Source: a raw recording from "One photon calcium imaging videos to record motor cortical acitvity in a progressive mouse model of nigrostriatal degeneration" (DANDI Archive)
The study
MitoPark mice, which progressively lose nigrostriatal dopamine neurons, and control mice were imaged repeatedly at several ages during a reach-to-grasp task, to follow primary motor cortex (M1) activity and skilled movement as striatal dopamine declines.

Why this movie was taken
It is one session from MitoPark mouse ncb1899 at the 16-week age point, freely moving; no reach times are given. Virally delivered CaMKII-GCaMP6f labels excitatory neurons (brighter when calcium rises), listed as layer 5 intratelencephalic cells, in M1 opposite the dominant paw. They are seen from the side through a prism lens with a head-mounted one-photon microscope. Left: fluorescence with out-of-focus glow; any vessels look dark. Right: local dF/F in the same field, blurred background subtracted (removing field-wide changes), zeroed at each pixel's 25th percentile; active neurons appear as bright spots, but vessel edges can also show with motion or width changes. Recorded at 20 Hz, 7 raw frames averaged per frame (0.35 s), so brief events are smoothed; 0 to 59.45 s, an excerpt of a longer recording. No motion or bleaching correction; fixed contrast; scale not recorded; the view may be rotated or mirrored.

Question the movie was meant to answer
Which M1 neurons are active during the session, when and where, and how does such activity compare across ages and with controls?

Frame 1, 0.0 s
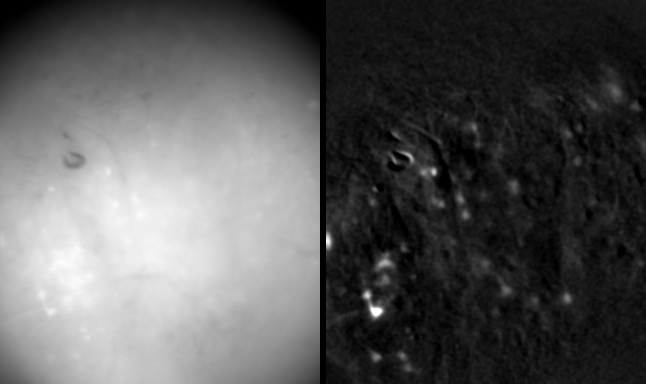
Excitatory neurons of primary motor cortex are being read out through GCaMP6f, which brightens when spikes open voltage-gated calcium channels and calcium enters the soma. The labelled cells are listed as layer 5 intratelencephalic neurons, a class known to project to other cortical areas and to both striata, so they feed the circuit that dopamine modulates. In MitoPark mice dopamine neurons lose mitochondrial function and degenerate over months; at 16 weeks the decline is probably well under way, though nothing here measures dopamine. The recording asks which cells fire, and when, in this freely moving animal.

At the start a sparse subset is already above its own baseline. The strongest calcium signal comes from a small cluster deep in the bright, strongly labelled patch, where two adjacent spots stand out, with a fainter group above them. Paired spots beside the dark curved structure and scattered dimmer cells across the field are moderately elevated, while most tissue is quiet. The curved structure, probably vessel or debris, and a nearby vessel-like line show paired light and dark edges, so the tissue is probably slightly displaced from its usual position; some spots, especially near sharp edges, may partly reflect that shift rather than spiking.

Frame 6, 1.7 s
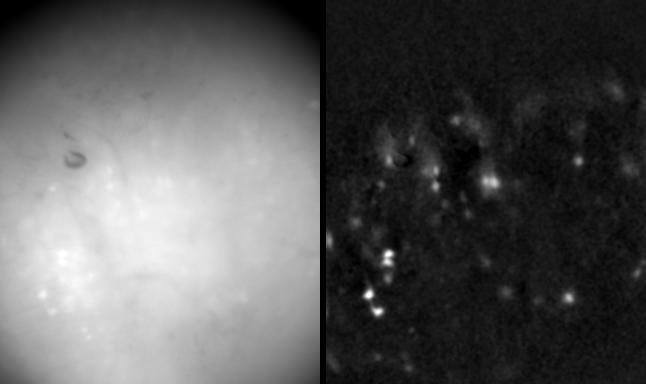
A new group of excitatory neurons is joining the active set while others fall silent. Near mid-field, tissue that was quiet at the start brightens from about 0.7 s and sharpens into two adjacent spots that are still bright at 1.7 s. GCaMP6f rises within roughly a tenth of a second of a spike burst, so a climb lasting about a second suggests continued or accelerating firing. The diffuse halo probably comes from out-of-focus cells or neuropil. A separate cell further from the curved structure also rises, and the upper pair in the strongly labelled patch intensifies.

Meanwhile the brightest lower cell in that patch dims, and several scattered cells fade as calcium is cleared. The active population is thus turning over, not rising together; whether this accompanies movement is unknown. The vessel-like edges largely fade, supporting the earlier idea of displacement, so small changes beside them remain doubtful, but the mid-field pair brightens too strongly and locally for a shift to be likely.

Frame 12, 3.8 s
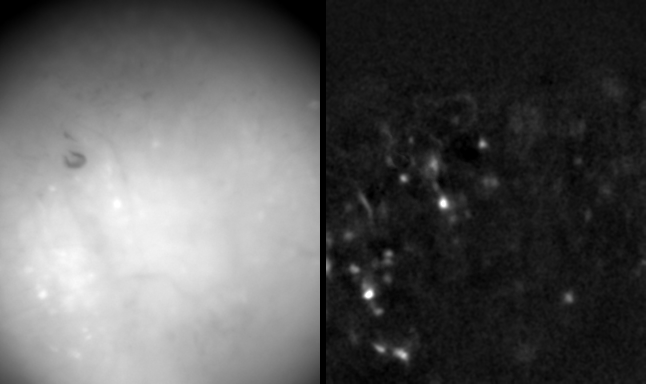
Firing passes to a different subset of excitatory neurons while the mid-field pair goes quiet. That pair dims steadily over about 2 s, slower than GCaMP6f alone usually decays after a brief burst, so its spiking probably tapers off rather than stopping at once. The upper pair in the strongly labelled patch fades similarly, yet a cell below it stays bright throughout, suggesting sustained firing.

Recruitment is staggered: a cell above the mid-field pair rises by 2.8 s, while another, nearer the patch, climbs from faint at 2.8 s to intense by 3.5 s. It also stands out in the raw fluorescence, which supports a real calcium rise. A faint strand runs from it toward the glow above; it may be a dendrite, but a separate spot already lay there at 1.7 s, so another soma could contribute. Two sites at the deep end of the patch brighten last.

A thin oblique streak appears just above the patch from about 3.1 s. Landmarks hold still then, so displacement is unlikely; it is more probably calcium in a dendrite, although a nearby vessel changing width could look similar. Behaviour remains unknown, so this sequence cannot be tied to a reach.

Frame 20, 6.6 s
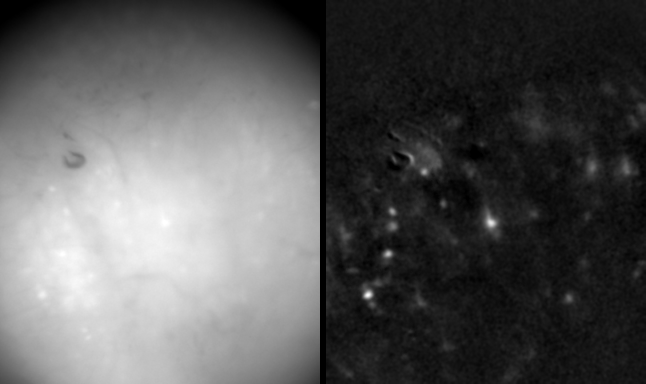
Firing keeps passing between small groups of excitatory neurons. The cell that climbed to intense by 3.5 s stays bright to 4.2 s, then fades over about 2 s. That is longer than GCaMP6f alone usually takes after a brief burst, so its spiking probably tapers off. The two sites at the deep end of the patch fade sooner and are nearly gone by 5.6 s. The cell that stayed bright in the patch is still conspicuous, but its calcium sags by about a third, so its firing continues at a lower rate rather than holding a flat plateau.

Recruitment resumes late. A neuron toward mid-field is at most faint at 5.6 s, clear at 6.3 s and bright at 6.6 s, in the raw fluorescence as well. A short streak above it may be its dendrite. Two cells on the far side rise by 6.3 s, as does a small column above the patch, suggesting some shared input.

Edges sharpen at the curved structure, but landmarks elsewhere hardly move. The rounded glow beside it is therefore more likely out-of-focus cells or neuropil than displacement.

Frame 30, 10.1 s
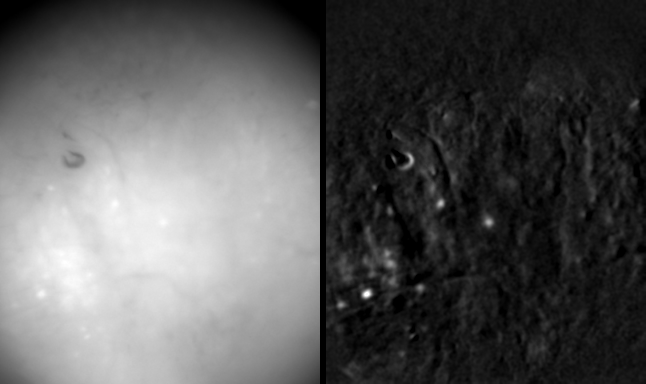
Several excitatory neurons reach peak calcium in turn before tissue movement disturbs the readout. The mid-field neuron is brightest around 7.3 to 7.7 s, and its streak lengthens upward. A cell at the deep side of the patch, peaking at 7.3 s, shows a similarly oriented streak. Two near-parallel processes rising from bright somata strengthen the dendrite reading; they are probably apical dendrites, which in pyramidal neurons point toward the pia.

The far-side pair peaks over the same period and fades by 9.4 s. Between the mid-field neuron and the patch, the neuron that fired at 3.5 s fires again, going from faint at 7.7 s to bright at 8.4 s, also in raw fluorescence, suggesting a burst; it then decays over about 2 s. The brightest deep patch cell, after its earlier sag, roughly doubles its calcium to a second peak near 8 s, so it fires in repeated episodes rather than steadily.

By 10.1 s vessel-like edges sharpen across the field and raw landmarks shift slightly, so the brain probably moved against the lens, perhaps with the animal's own movement. Faint new patch signals are therefore doubtful.

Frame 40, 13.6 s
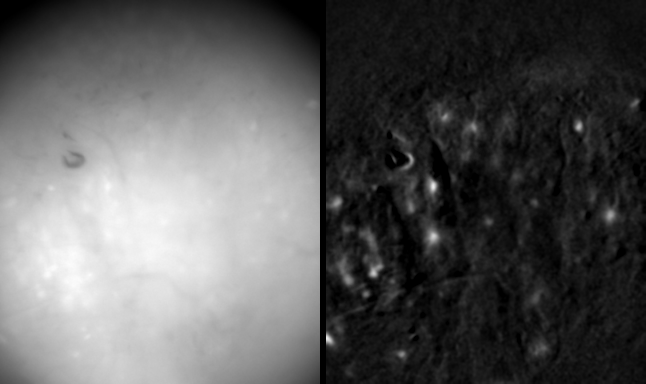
A broader set of excitatory neurons is being recruited as the earlier active cells quieten. The deep patch cell that had stayed high for several seconds dims sharply between 11.2 and 11.9 s, so its sustained firing probably subsided. The mid-field cell and one nearer the curved structure also fade.

Two sites between the curved structure and mid-field rise from about 11.2 s. The upper is first elongated and later compact; the lower sharpens from a haze and stays bright to 13.6 s, suggesting continued or repeated firing. A patch cluster with a streak above it, perhaps dendrite, peaks near 11.9 s. Far-side cells join by 12.6 s, and two upper cells strengthen last, consistent with partly shared input but staggered firing.

Vessel edges weaken at 10.8 and 12.6 s while many spots persist, which favours calcium over displacement. Some patch signals doubted at 10.1 s were therefore probably real. The edges' repeated return suggests intermittent brain motion, without identifying the behaviour.

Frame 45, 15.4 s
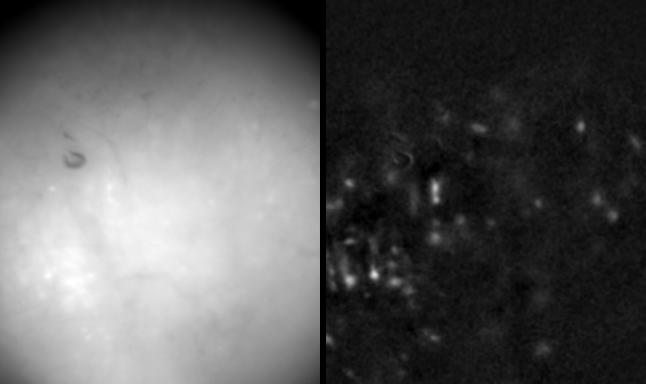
Activity shifts into the strongly labelled patch while several excitatory neurons elsewhere pass their peak. The vessel-like edges nearly vanish by 14.0 s yet most spots remain, so the broad recruitment seen at 13.6 s was largely real calcium.

Between the curved structure and mid-field, the lower neuron fades from 14.0 s, with a small spot just above it briefly strengthening around 14.3 to 14.7 s. The upper neuron stays bright, and a second spot appears immediately beneath it by 15.0 s. This is probably an adjacent cell starting to fire, although a process of the same cell could look similar. An upper cell and a small far-side neuron peak near 14.3 s, then decline.

In the patch, one deep cell peaks around 14.3 s, several neighbours emerge by 14.7 to 15.0 s, and another sharpens by 15.4 s. This staggered local recruitment may reflect shared input or mutual excitation. Streaks rising from two bright somata are probably apical dendrites. No reach can be inferred.

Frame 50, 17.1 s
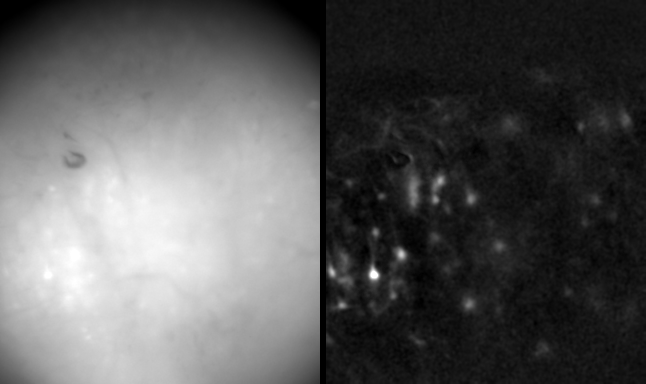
One excitatory neuron in the strongly labelled patch now fires hard as the active set around it turns over. After a slight dip at 15.7 s its calcium climbs to a very bright level by 16.4 s and holds to 17.1 s, with a matching bright soma in the raw fluorescence, so spiking probably accelerated and then continued. Its soma tapers into a thin process rising toward a small spot that appears by 16.8 s, strengthening the apical-dendrite reading; the spot could be dendrite or another cell.

A neighbour sharpens from haze between 16.1 and 17.1 s, while the deep cell on the other side fades. Two mid-field cells, well separated, rise together from about 16.4 s, perhaps through shared input, as the far-side pair dims.

Below the curved structure, the earlier upper neuron fades and another spot beside it brightens, probably an adjacent cell. The broad streak nearby also intensifies, perhaps as overlapping dendrites or unresolved somata. Faint vessel-like outlines appear higher up at 17.1 s, but landmarks stay in place, so a change in vessel width or focus fits better than bulk movement.

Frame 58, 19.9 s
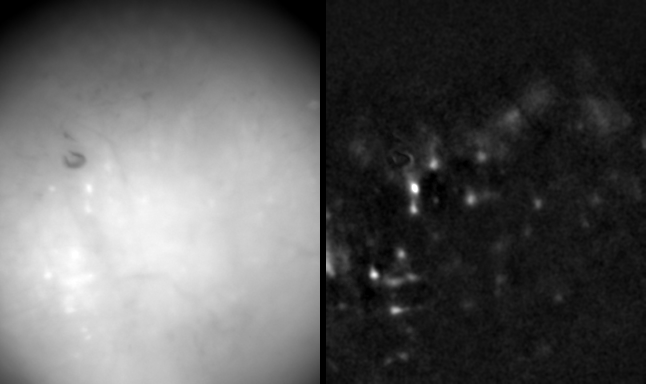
A pair of excitatory neurons just below the curved structure becomes strongly active. The hazy streak there sharpens into a compact, intense upper spot by 18.5 s and a distinct lower one soon after, both also in raw fluorescence. With landmarks steady, the streak seen at 17.1 s now looks more like two somata, though a focus shift could aid the sharpening. The cells beside them fade over the same seconds and are quiet by 19.6 s.

The hard-firing patch neuron stays very bright to 19.6 s, though its calcium has eased from its peak near 16.8 s and its process fades first; by 19.9 s the soma starts to dim, so its spiking probably slackens. Deeper in the patch, another site brightens by 19.6 s with a sideways tail, perhaps a dendrite or a neighbouring cell.

From 18.2 s a diffuse band brightens across the upper tissue and then partly subsides. If that side faces the pia, this may be apical-tuft calcium or out-of-focus cells. Raw fluorescence across the whole field also rises by about 3% to a peak at 18.9 s, then falls within a second; neuropil calcium, blood volume or illumination could each cause that.

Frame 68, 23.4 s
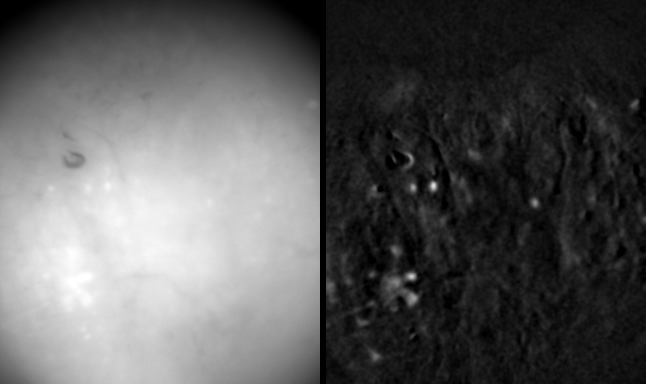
Firing passes from one excitatory neuron to its neighbour below the curved structure. The intense upper cell fades gradually from 20.6 s and its lower partner is nearly gone by 22.4 s. Beside them, a site quiet at 21.0 s is faint at 21.7 s and bright by 22.7 s, also in raw fluorescence. This is probably one of the cells that fell quiet before 19.6 s firing again. Such local alternation could reflect changing input or inhibition, but neither is measured.

In the patch, the formerly hard-firing neuron keeps fading and the deep site with the sideways tail dims after 21.0 s, while a nearby compact spot sharpens at 20.6 s. The upper diffuse band persists and then largely fades by about 22.4 s while landmarks hold still, which makes displacement an unlikely cause. A far-side glow peaks at 22.4 to 22.7 s.

An irregular patch glow builds from 22.7 s and is clear by 23.1 s, before vessel edges emerge across the field at 23.4 s, probably from brain motion. Its start is therefore probably calcium, although its shape at 23.4 s may be distorted; the compact neighbour, bright beforehand, is credible.

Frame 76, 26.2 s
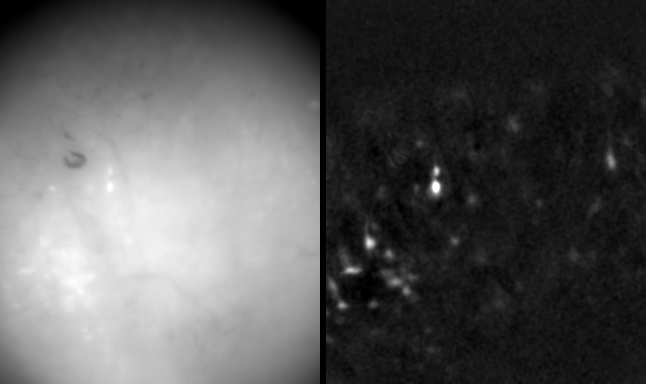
Two excitatory neurons below the curved structure become strongly active, one after the other. The brighter of the two side-by-side cells dims slightly by 23.8 s. A spot directly above it then appears by 24.5 s and is about as bright by 24.8 s. From 25.2 to 25.9 s the lower cell surges to very bright and holds, which suggests a renewed burst. Their different timing favours two somata over a soma and its dendrite, and both also show in raw fluorescence. The cell alongside and the mid-field cell fade.

In the patch, a sideways-elongated signal appears by 24.5 s and persists, perhaps a soma with a basal dendrite or adjoining cells. A cell at its upper edge and a far-side cell are both bright by 25.9 s, each with a thin rising process, probably an apical dendrite; shared input is possible.

Vessel edges almost disappear by 25.9 s as these signals stay bright, so displacement cannot readily explain them. Part of the patch glow that built up around 23.1 s also survives as compact spots, which supports its having been real calcium.

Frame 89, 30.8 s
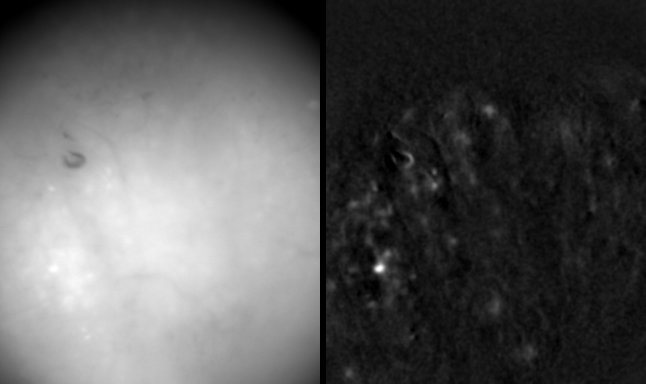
The two excitatory neurons below the curved structure reach a joint peak, then fall quiet as firing moves back into the strongly labelled patch. The upper cell catches up with its partner by 26.9 s, and both stay very bright to 27.6 s. A thin process rises above the upper cell, probably an apical dendrite. By 28.7 s the lower signal is oblique although landmarks have not moved, so a neighbour has probably joined. The group then fades over about 2 s, including at 30.1 s when vessel edges are weak, so its spiking probably really declines.

In the patch, the upper-edge cell dims steadily from 27.6 s and is nearly gone by about 29.4 s, so its firing probably tapers off. Another cell is bright at 28.7 s, dims, then surges by 30.8 s, also in raw fluorescence, suggesting a renewed burst. A small upper mid-field cluster peaks near 28.7 s.

At 30.8 s vessel edges and streaks return, making the surrounding faint signals doubtful.

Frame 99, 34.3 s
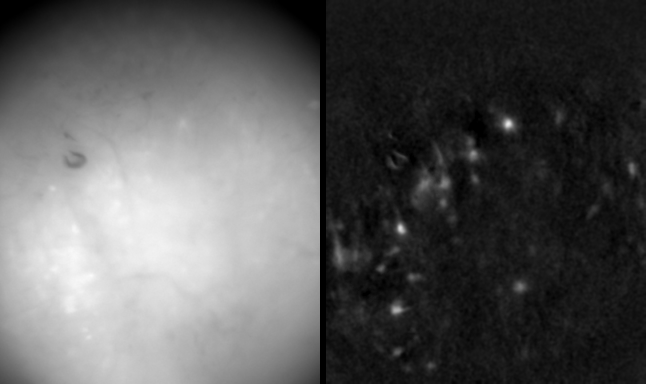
Activity spreads from one hard-firing patch neuron to a staggered, wider set of excitatory neurons. The patch cell's calcium peaks near 31.5 s, with a thin process rising above its soma, probably its apical dendrite. It then fades by 34.3 s, so spiking probably tapers off. A neighbour just above it lights up by 31.8 s, peaks around 32.5 s and fades in turn.

In the upper mid-field, a cell with a streak above it brightens by 31.5 s. An upper spot sharpens within that streak by 32.5 s, and a third between them by 33.2 s. This third spot outlasts the others, so the column probably contains several somata rather than only one dendrite.

From 33.2 s an uppermost cell climbs to intense by 34.3 s, also in raw fluorescence. A patch-edge neuron, a deep patch site and the hazy group below the curved structure strengthen too. Most vessel edges are weak then, which favours calcium; overlapping rises suggest partly shared input.

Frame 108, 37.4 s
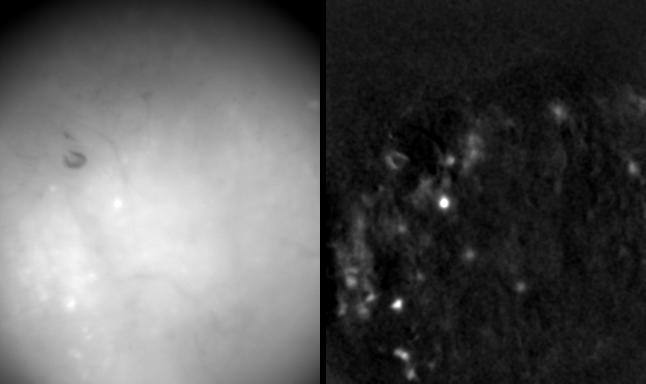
One excitatory neuron at the edge of the hazy group below the curved structure now fires hard while its neighbours quieten. Its soma and the cell just above it are bright by 35.0 s, with thin streaks rising above them, probably apical dendrites, and the adjoining haze is strongest then. The upper cell and haze fade, but the lower soma surges by 36.4 s and holds to 37.4 s, conspicuous in raw fluorescence too. The group's shared rise may reflect common input, including to out-of-focus cells or neuropil, while the surge suggests extra spiking in one cell.

The deep patch site climbs to very bright by 35.7 s and persists, consistent with sustained firing, and deeper sites join below it. The uppermost cell and the patch-edge neuron decline, as a small cell near the curved structure, one in mid-field and another high on the far side rise after 35.3 s.

Vessel-like edges strengthen by 37.4 s, so the patch's new irregular glow is doubtful.

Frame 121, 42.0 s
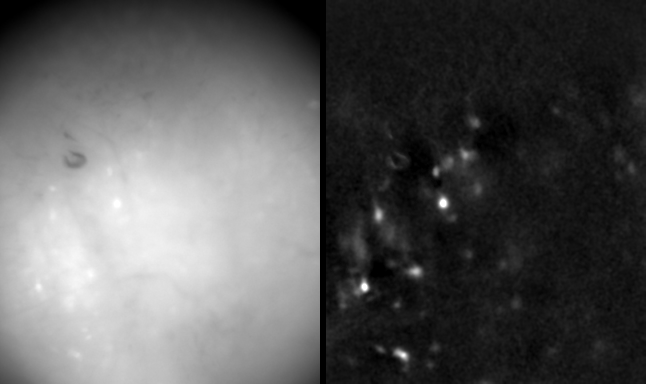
One excitatory neuron below the curved structure keeps firing hard while activity around it is handed on. Its soma stays near peak calcium throughout, far longer than GCaMP6f decay after one burst would allow, so spiking probably continues.

The very bright deep patch site fades after 38.1 s and is nearly gone by 42.0 s. Another patch neuron, small at 39.9 s, is intense by 40.6 s and holds, also in raw fluorescence. A cell at the patch's upper edge rises over the same period, and a streaked haze nearby condenses into a compact soma by 42.0 s; the streak may be its dendrite.

In the upper mid-field, haze resolves into two adjacent spots by 38.8 s, then a single tapering one that fades as two sites nearer the curved structure emerge. Two mid-field cells peak together near 39.9 s, perhaps through shared input.

By 42.0 s vessel edges are weak and much of the irregular patch glow has gone, consistent with displacement, while the compact cells remain.

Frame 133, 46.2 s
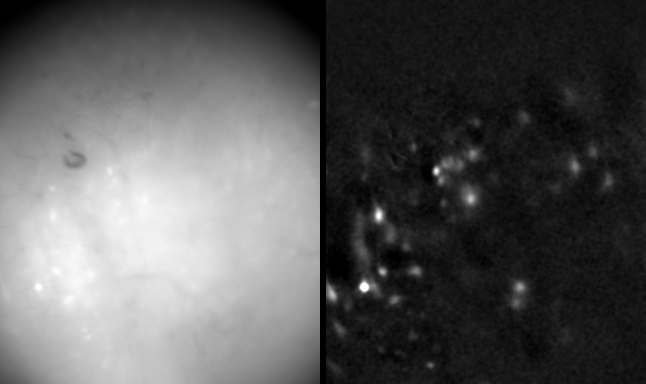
The long-firing excitatory neuron below the curved structure finally quietens as firing passes to its neighbours. Its calcium falls gradually from 42.7 s to almost nothing by 46.2 s, so spiking probably tapers off. The cell just above it brightens as the decline begins, peaks around 43.4 to 44.1 s and remains active. Beside them, a streak resolves into several spots by 45.5 s and haze condenses into a soma, suggesting a local group rather than one long dendrite.

In the strongly labelled patch, the intense neuron stays bright throughout, consistent with sustained firing. The hazy column above it is broader than a single dendrite, so it may include out-of-focus cells or neuropil. The upper-edge cell dips near 44 s, then recovers, probably through renewed firing.

Two adjacent deep mid-field cells rise in sequence, lower first, while far-side cells peak near 44.1 s, dim and return. Elongated patch-margin signals brighten late while landmarks hold still, so they are probably active cells or processes rather than displacement.

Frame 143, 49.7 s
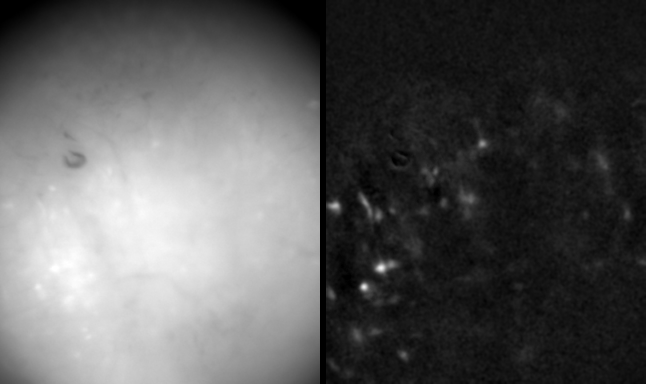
Firing passes from the long-active patch neuron to its close neighbour as most of the earlier active excitatory neurons quieten. The first neuron stays very bright to 47.2 s, then declines to a clearly weaker level by 49.7 s, so its spiking probably slackens. The neighbour just above it climbs from 46.9 s, is bright by 48.6 s and holds, also in raw fluorescence. A sideways extension appears on it only at 49.7 s, perhaps an adjoining cell or a basal dendrite.

The deep mid-field pair is nearly gone by 47.9 s, and the patch's upper-edge cell and hazy column fade. Below the curved structure, the bright cell dims as a fainter neighbour briefly matches it at 48.6 s. A neuron at the patch's outer margin brightens by 48.6 s, and a small upper mid-field cell by 49.7 s; both show in raw fluorescence.

A thin oblique streak beside the upper-edge cell emerges from about 48 s, also in raw fluorescence, where a similar streak showed at 3.8 s. Landmarks hold still, so it is probably calcium in a dendrite rather than a displaced edge, though a vessel changing width nearby cannot be excluded.

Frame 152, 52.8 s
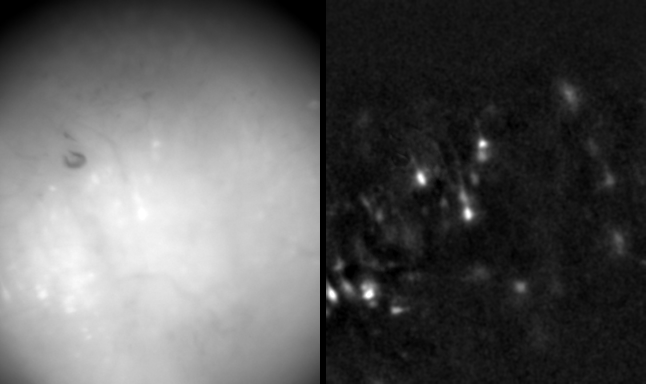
Firing leaves the patch's neighbouring pair and builds in several excitatory neurons outside it. The sideways extension seen at 49.7 s matches its adjacent soma by 50.4 s and both then fade together, so it was more likely an adjoining cell than a dendrite. Below it, the first patch neuron gains a close partner by 50.7 s. This partner dips, then surges to intense by 52.8 s; it is probably the deep patch cell that was active over the first 11 s, firing again.

Below the curved structure, the long-firing neuron that fell quiet by 46.2 s is bright again by 50.4 s with a smaller neighbour, and both fade over about 2 s. In mid-field, a deeper neuron is distinct by 51.1 s and climbs to intense by 52.5 s, also in raw fluorescence. A thin process above its soma emerges as it peaks, probably calcium in the apical dendrite. Two upper mid-field spots strengthen together, and another cell below the curved structure jumps from hazy to intense between 52.5 and 52.8 s, suggesting a burst. A deep cell and a far-side cell rise more slowly.

Elongated patch-margin signals peak near 51.8 s with landmarks still, so they are probably calcium.

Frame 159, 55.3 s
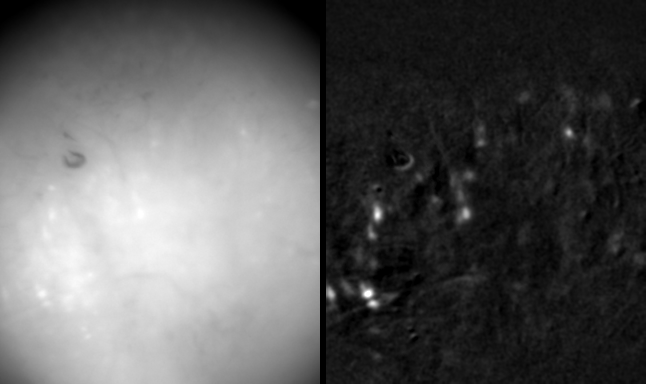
Firing drains from the excitatory neurons outside the strongly labelled patch and builds in a new pair between the patch and the curved structure. The cell that burst below that structure fades from 53.5 s and is faint by 54.6 s. With no sustained plateau, this fits a brief burst followed by calcium clearance. The intense mid-field neuron holds to about 53.9 s, then dims with its process. Its soma broadens sideways by 54.9 s, perhaps because an adjoining cell joins. The upper mid-field pair and the deep cell also fade.

The new pair rises in sequence: the upper cell strengthens gradually from 53.2 s and the lower follows from 53.9 s, and both are bright by 54.9 s. In the patch, one neuron stays intense, consistent with sustained firing, as a close neighbour strengthens by 54.6 s. On the far side, the uppermost cell fades while a compact cell below it becomes bright by 55.3 s, also in raw fluorescence.

Vessel edges sharpen at 55.3 s, so the faint new streaks are probably displacement, but the pair brightened beforehand.

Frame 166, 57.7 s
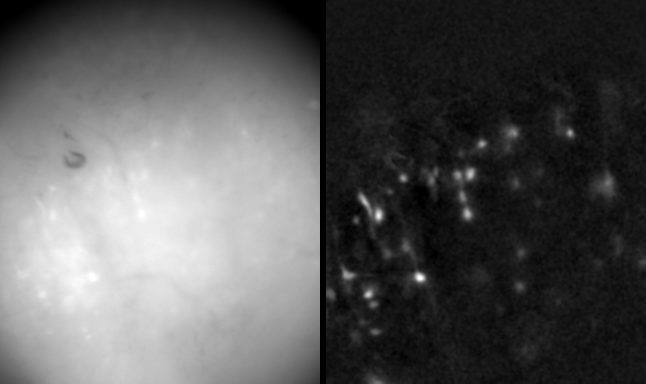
Recruitment broadens across the excitatory population as the long-active patch neuron declines. That neuron stays intense to 56.0 s and dims steadily to 57.7 s, so its spiking probably slackens. At the patch's mid-field edge, another is faint at 57.0 s and very bright by 57.7 s, also in raw fluorescence, suggesting a strong burst. A thin process rises from it, probably its apical dendrite, where back-propagating spikes can admit calcium.

Of the pair below the curved structure, the upper cell stays bright while the lower fades by 56.7 s. A long oblique process beside them then brightens. It passes the bright soma toward a small spot nearer the patch, so it may be the dendrite of that deeper cell.

In mid-field, two side-by-side cells brighten above the active column by 57.4 s, as haze above them and on the far side strengthens. Deep cells follow by 57.7 s. Vessel edges weaken meanwhile, favouring real calcium, and the clustered timing suggests partly shared input; no reach can be inferred.

